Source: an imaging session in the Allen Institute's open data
# Surge, silence and slow waves around one rewarded neuron in motor cortex

For twenty minutes, a mouse earned water through the brightness of one neuron in its motor cortex. It succeeded on 105 of 107 trials, which looks like mastery of a single cell. But the rule was lenient, and one reward in six arrived without a full burst from that neuron. The chosen cell was one member of a broad surge that ran through the patch before reward and collapsed as the water came. And when it burst between trials, to no purpose, several of its usual companions barely responded.

Underneath ran a slow wave, about one cycle every second and a half, which faded during each surge, kept time with short bouts of licking and grew as the session wore on. This session shows little learning. It shows how a patch of cortex switches between effort, drinking and waiting, and how much of a "single-neuron" signal belongs to those switches.

## The circuit and the task

The cells lay 125 micrometres deep in primary motor cortex, in upper layer 2/3, of a five-month-old, head-fixed male mouse. Excitatory neurons in this layer combine sensory, thalamic and other cortical input, excite one another, and drive the deeper cells that carry commands out of the cortex. Here they made GCaMP6s, a protein that brightens for a second or two after a cell fires. Twenty-three cells picked by the experimenter were followed at 19 frames per second, for 3.6 minutes of rest and then through the task.

One of them, the conditioned neuron, controlled a water spout. After a sound cue, its fluorescence above a threshold stepped the spout toward the mouth, faster when brighter. Nine steps within ten seconds brought the spout into position, and the next lick released water. In the pause that followed, the rig commanded a spell of blue light, and a new trial began only once the neuron was quiet. The mouse was not naive: it had won 10 of 11 unimaged trials a few minutes earlier.

Each cell's signal also contains a glow shared across the field, probably from the surrounding mesh of axons and dendrites, and a frame-to-frame flicker of measurement noise. The spout responded to cell, glow and flicker together. Below, a "burst" is a rise of at least 80% of baseline fluorescence beyond the estimated glow. Single spikes will mostly have been missed.

## The conditioned neuron was ready from the start

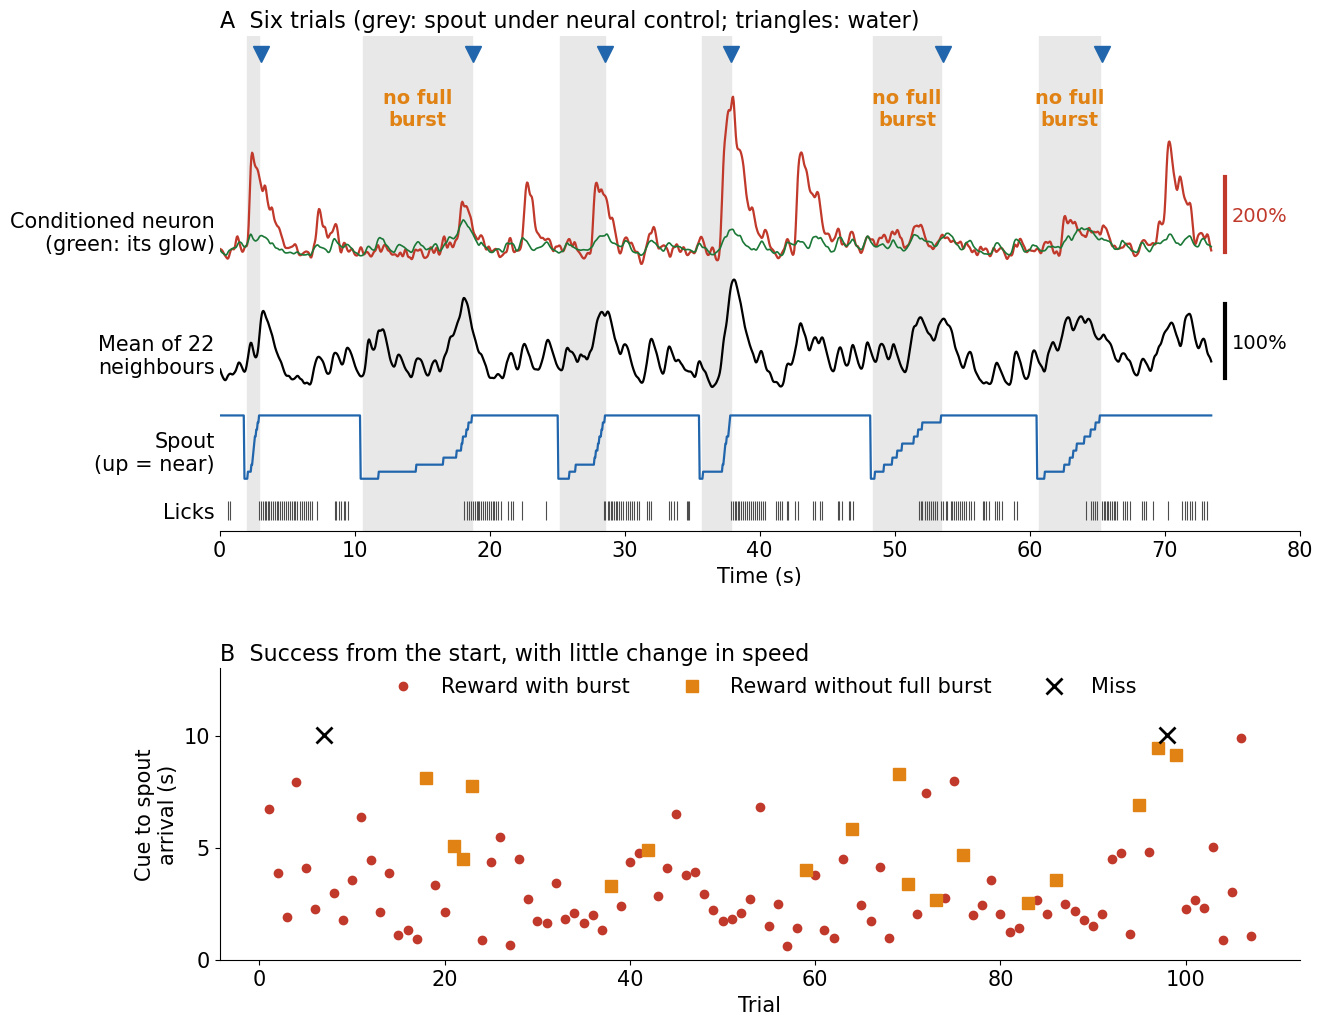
The conditioned neuron burst 6.9 times a minute in the task, against 1.4 at rest, where it burst only five times in all. Its neighbours changed less, from a median of 2.1 at rest to 3.9. The spout typically crept and then rushed, making 65% of its steps in the last second.

The neuron needed no visible training. It burst in nine of the first ten trials. Its bursts in trials measured 186% in the first quarter and 187% in the last, and their size did not depend on the time since the previous burst. The spout took a median of 3.4 seconds to arrive in the first 20 trials and 2.7 thereafter. That hints at early improvement, but the trend over the first 40 trials was uncertain (p = 0.06), and over the whole session there was none.

The neuron did respect the trial. The pause after reward varied, so moments equally distant from the last drink can be compared. Between 5.5 and 10 seconds after a reward, it burst 17 times a minute if the next trial had begun and 8 times if it had not (p = 0.004). Yet its first burst came late and irregularly, a median of 1.6 seconds after the cue, with the middle half spread from 0.8 to 3.2 seconds. The cue and the retreating spout probably raise the odds of a self-started action that happens to recruit this cell.

In other mice on this task, conditioned neurons roughly doubled their activity over 40 trials while most neighbours changed little (Daie and colleagues, 2026, preprint). This mouse may already have had a suitable action, or found one before imaging resumed.

## Some rewards needed little from the neuron

On 17 of the 105 rewarded trials, the conditioned neuron produced no full burst, though its own signal typically still rose by about 50%. The stretch shown above was chosen to include three of the 17. Such trials were slower, 4.9 seconds against 2.4, but they still paid.

The threshold sat close to the background. The neuron's baseline was 21% brighter in the task than at rest, so even when quiet it flickered above threshold in 20% of frames, against about 5% at rest. The spout advanced 9.5 steps per second during bursts and 1.1 while the cell was near baseline. The slower pace is just enough to finish in ten seconds, and it supplied a third of all steps. Played through the spout's rule, the resting signal would have won about 28% of trials, and about three quarters if scaled up to task brightness.

Baseline, glow and flicker, with the neuron's own rises removed, would still have won about 70% of trials, but typically in eight or nine seconds. The flicker mattered most. With the glow held steady about 60% would have been won, and without flicker none. The neuron's bursts therefore mainly bought speed. One guess is that this explains the absent learning: a rule that usually pays anyway gives the circuit little reason to single out one cell.

Meanwhile the neighbours rose as much before rewards without a burst as before the others, by 23% against 24%. The local surge can therefore occur without a burst from this member, and its glow helps the spout along.

## Most of the patch surges before reward

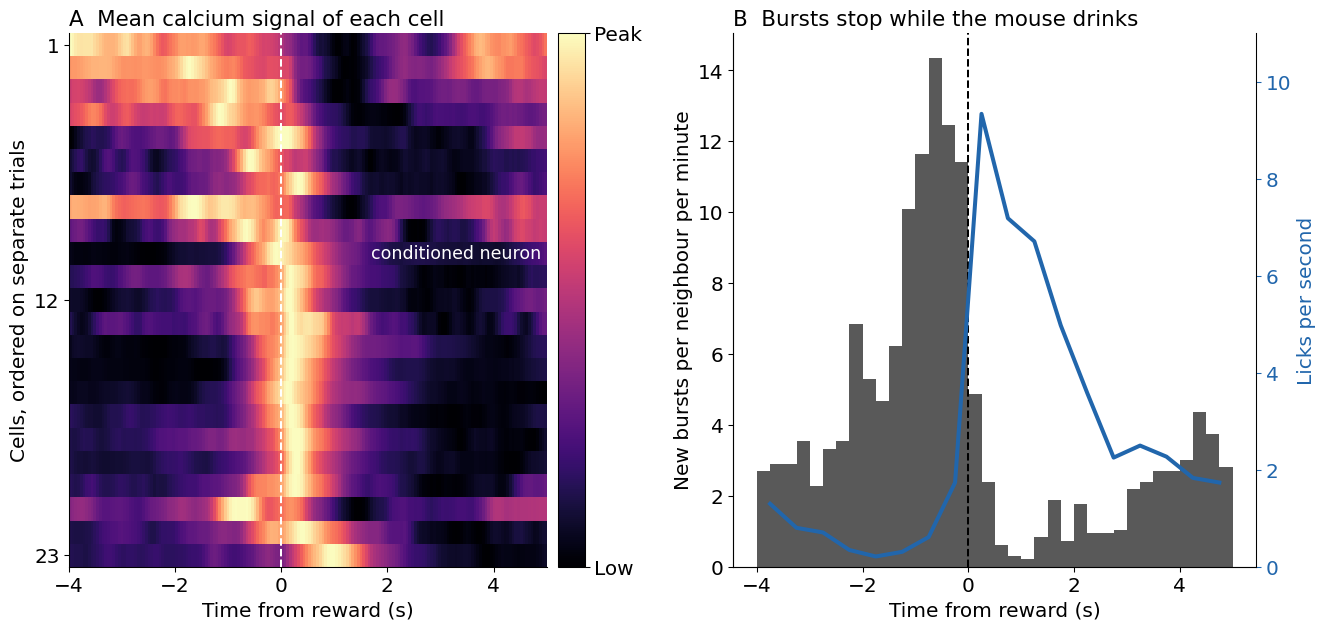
In the second before reward, all 23 cells were brighter than expected from randomly shifted reward times. Some of that was glow, whose removal cut the average correlation between cells from 0.22 to 0.07. But 19 of the 22 neighbours still rose significantly without it. The conditioned neuron rose most, 63% above its session average, as it should when its own activity sets the time of reward. One neighbour with no control over the spout came close, at 56%, and the typical neighbour rose about 20%.

Any single surge was much sparser than the average suggests. A median of seven neighbours burst around each reward. Individual neighbours joined between 5% and 65% of the time, so membership changed from trial to trial.

Each cell's average role nonetheless held steady. Time courses around reward matched between the two halves of the session with a median correlation of 0.94, and peak times moved by a median of 0.1 seconds. No cell's response grew or shrank reliably. Such wide involvement probably reflects the choice of active cells, and says little about the many unselected ones.

The likeliest source is a shared drive tied to body movement, which each cell passes on with its own probability. The brain shifted about 0.85 micrometres before reward, against 0.46 on average, suggesting that the mouse moved. Image displacement itself accounted for only a median 8% of each cell's variance, though it was sampled just once a second.

## The patch falls quiet while the mouse drinks

The neighbours began 12 bursts per cell per minute just before reward. From 0.5 to 2.25 seconds after it, they began 0.9. That is a thirteenfold fall, to about half their resting rate, while the tongue was licking six times a second. Bursting recovered three to four seconds after the reward. The conditioned neuron never began a burst in the 2.6 seconds after any of the 105 rewards.

The turn was sharp. Average fluorescence peaked about 0.1 seconds after the rewarded lick and then fell. On the few trials when that lick came late, the peak came late too. Yet surges also ended without water. After 54 unrewarded ones, bursting fell from 9 to 2.6 per cell per minute. After reward it sank to about a third of that level, even for surges of similar size.

Fatigue is a poor explanation. Cells that had sat out the surge were silenced as well, bursting 0.4 times a minute, against 3.7 after equally quiet spells at other times. The conditioned neuron could also repeat itself when no water came. It burst again within about three seconds after 16 of 54 bursts between trials, but after only 3 of 85 within trials.

Steady drinking evidently does not drive these cells. They may serve a limb or postural action that stops once the goal is reached, withdrawing their input. Local inhibitory neurons could also shut them down. Those were not visible here, and the session cannot separate the effect of water from that of ceasing to move.

## The same burst keeps different company

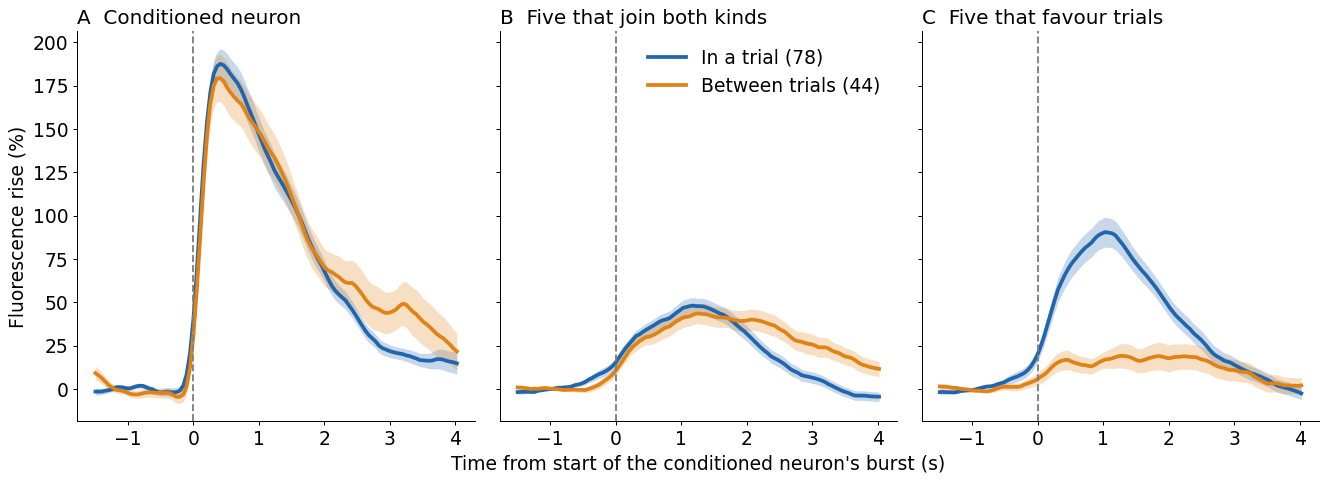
Of the conditioned neuron's 139 bursts, 54 came between trials, when nothing could be earned. They were costly, since they held up the next trial: pauses containing one lasted a median of 9.2 seconds, against 6.6 without. They were also as large as the useful bursts, and nearly identical in shape. The figure compares well-separated bursts of each kind, with shading for the standard error.

The neighbours told the two apart. Five cells rose by an average of 77% with bursts in trials, but by only 16% with bursts between them. Five others joined both kinds, rising 41% and 36%. These groups were picked from the same bursts, so the better test uses bursts held aside. There, the 22 neighbours identified the kind of burst with 72% accuracy, where chance is 50% and shuffled labels rarely exceeded 60%. The conditioned neuron alone scored 46%. The glow alone scored 70%, however, so much of the distinction lies in the overall strength of the surge.

Lingering silence from the last drink does not seem to explain the gap. Even more than five seconds after reward, the trial-favouring cells rose by only 23% between trials. The other group also weakened for these late bursts, to 21%, so the division is probably one of degree.

The difference unfolded with the burst. In the 0.4 seconds beforehand, the neighbours' rise gave no clue, at 51% accuracy. A burst in a trial then sent the spout rushing in, with water a median of 0.9 seconds later, and the brain moved twice as far, 0.83 against 0.40 micrometres. The trial-favouring cells also rose, by 54%, around rewards without a full burst. They may therefore report the approaching spout, or drive the mouse's movement to meet it. Against a purely sensory reading, the strongest of them also rose with all five of the conditioned neuron's bursts at rest, when no task was running.

The conditioned neuron can thus give the same output with or without a strong surge around it. The extra company may be a consequence of what the burst sets in motion, and need not mean that a different ensemble caused it.

## A few cells keep their own timetable

One cell was active while the mouse waited. It burst 9.0 times a minute between the cue and the spout's final approach, against 3.7 late in the pause, and peaked 1.1 seconds before reward, ahead of the conditioned neuron. No other cell favoured the wait so strongly. Intriguingly, the rig had been set to use this cell as its controller shortly before the unimaged trials. Its early firing might be an older solution that the mouse still tries first. That is a guess, because the record does not confirm which cell controlled those trials.

Another cell peaked 0.9 seconds after reward, when the rest were falling silent, and could easily be mistaken for a reward detector. It rose 67% after ordinary rewards and 51% after rewards without a burst. But it also rose 71% at the same delay after the conditioned neuron's unrewarded bursts. It more probably marks the end of an action, such as a limb settling back.

Two further signals moved together, with a correlation of 0.78 in the task and 0.66 at rest. For about 80 seconds in mid-session they ran at three to five times their usual activity, while the conditioned neuron and the speed of the trials changed little. They shared little frame-to-frame noise, so they are not one measurement duplicated. They could be two cells with a common input, or two parts of one cell.

## Slow waves keep time with licking and grow with the session

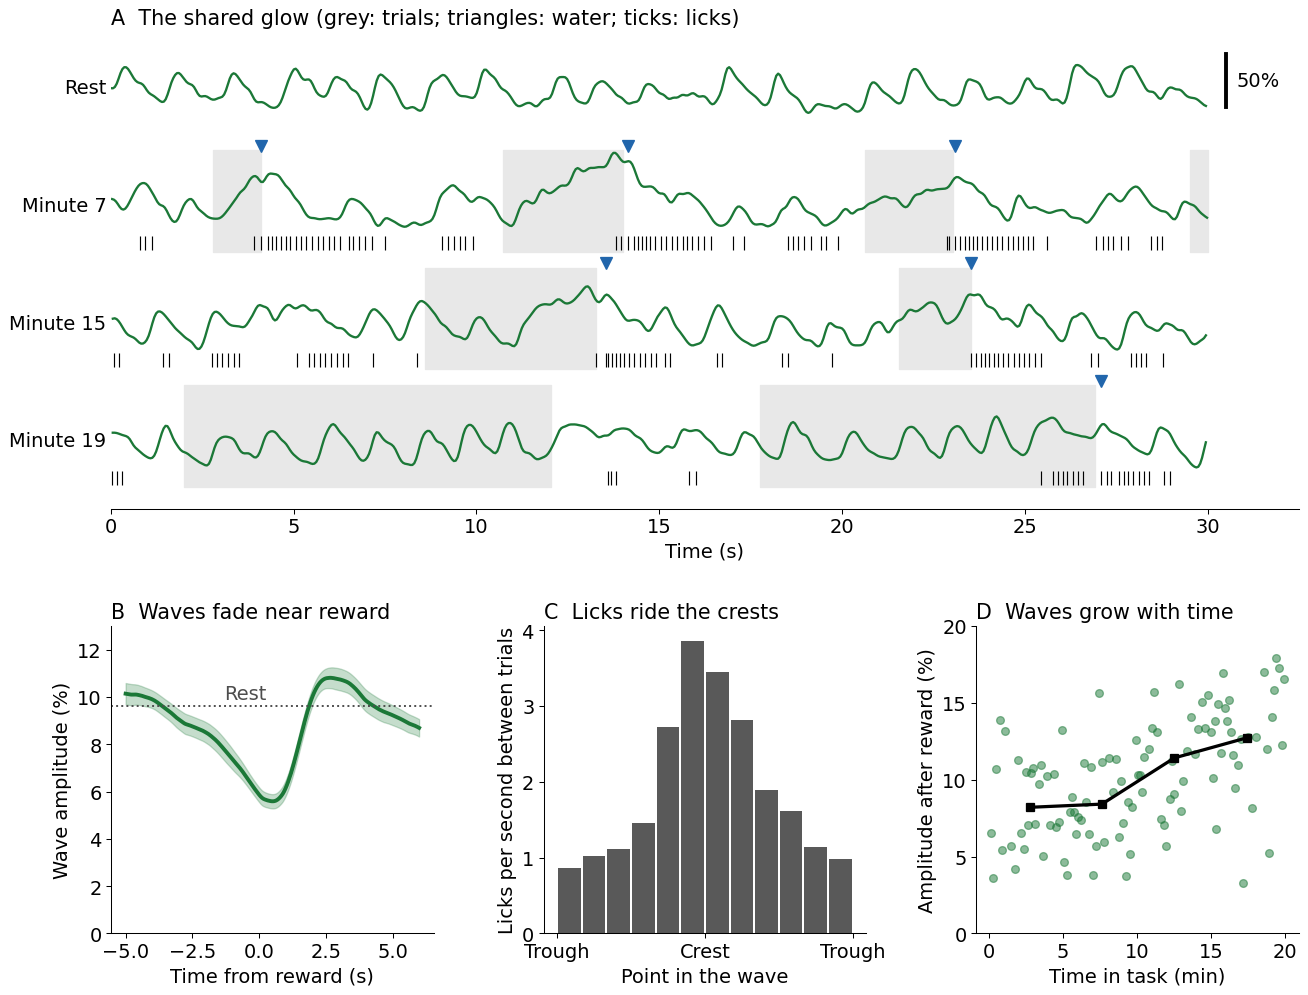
At rest, the shared glow rose and fell at about 0.7 cycles per second, by roughly 25% from trough to crest. Every cell's signal carried this wave to some degree, and it bore little relation to image displacement. It persisted in the task, a little slower. The amplitude of its rhythmic part, 10% at rest, dropped to 6% around reward and rebounded to 11% two to four seconds later.

Once the main drink was over, the mouse kept licking in bouts of about three licks, which began a median of 1.4 seconds apart. These bouts rode the wave. Licking was about four times as frequent at the crest as in the trough, and 69% of these licks fell in the crest half of the cycle, against 48% expected. The glow began to rise about 0.4 seconds before the tongue first touched the spout.

The waves also grew. In the seconds after reward, their amplitude rose from 8.5% in the first quarter of the session to 12.7% in the last (rank correlation with trial number, 0.54). Over the same period, licks in the four seconds after reward fell from 22 to 17. With both trends removed, larger waves still went weakly with fewer licks (correlation −0.26). The field drifted about four micrometres, but changes in baseline brightness did not explain the growth, and faster fluctuations grew much less.

Four of the five slowest trials fell among the last eleven, though the final one followed a rise in the threshold. In the late miss shown in the bottom trace, the waves roll through the whole trial and no surge interrupts them. The waves even helped move the spout: 62% of steps made while the conditioned neuron was quiet fell in the crest half of the cycle, against 47% expected. They were no general forecast of performance, however. Their size before the cue did not predict the speed of the next trial (correlation −0.06).

Other work shows that the cortex of a quiet, awake rodent produces large, slow, shared fluctuations. These give way during activity, under thalamic and cholinergic input (reviewed by Poulet and Crochet, 2019). This patch may have slipped further into such a state as thirst eased. But the link to licking means the waves need not be idling at all. Each crest could accompany the start of a small mouth movement, which would go unrecorded at rest or with the spout out of reach. Some related GCaMP mouse lines also show abnormal, epilepsy-like events (Steinmetz and colleagues, 2017). The smooth, behaviour-linked waves here fit those poorly, but a contribution from the mouse line or from blood flow cannot be excluded.

## What remains open

These are 23 selected cells in one mouse on one day. Body movements and pupil size were not available, so the action behind the surge is inferred. Timing between cells is good to a frame, and timing against behaviour probably to about a tenth of a second.

The blue-light command lasted one to four seconds and started 2.25 seconds after each reward. The mouse had been injected with an unnamed virus, and whether light reached the brain is not recorded. The glow dipped abruptly by a few percent at the command's onset, and licking picked up slightly after it ended. It came too late to start the silence after reward, but it could have shaped the recovery and the activity between trials. The waves did not need it, since they also ran at rest and during trials.

Within those limits, the mouse appears to have answered the cue with a surge that spread well beyond the rewarded cell. The conditioned neuron usually went along, and when it did, the water came twice as fast.

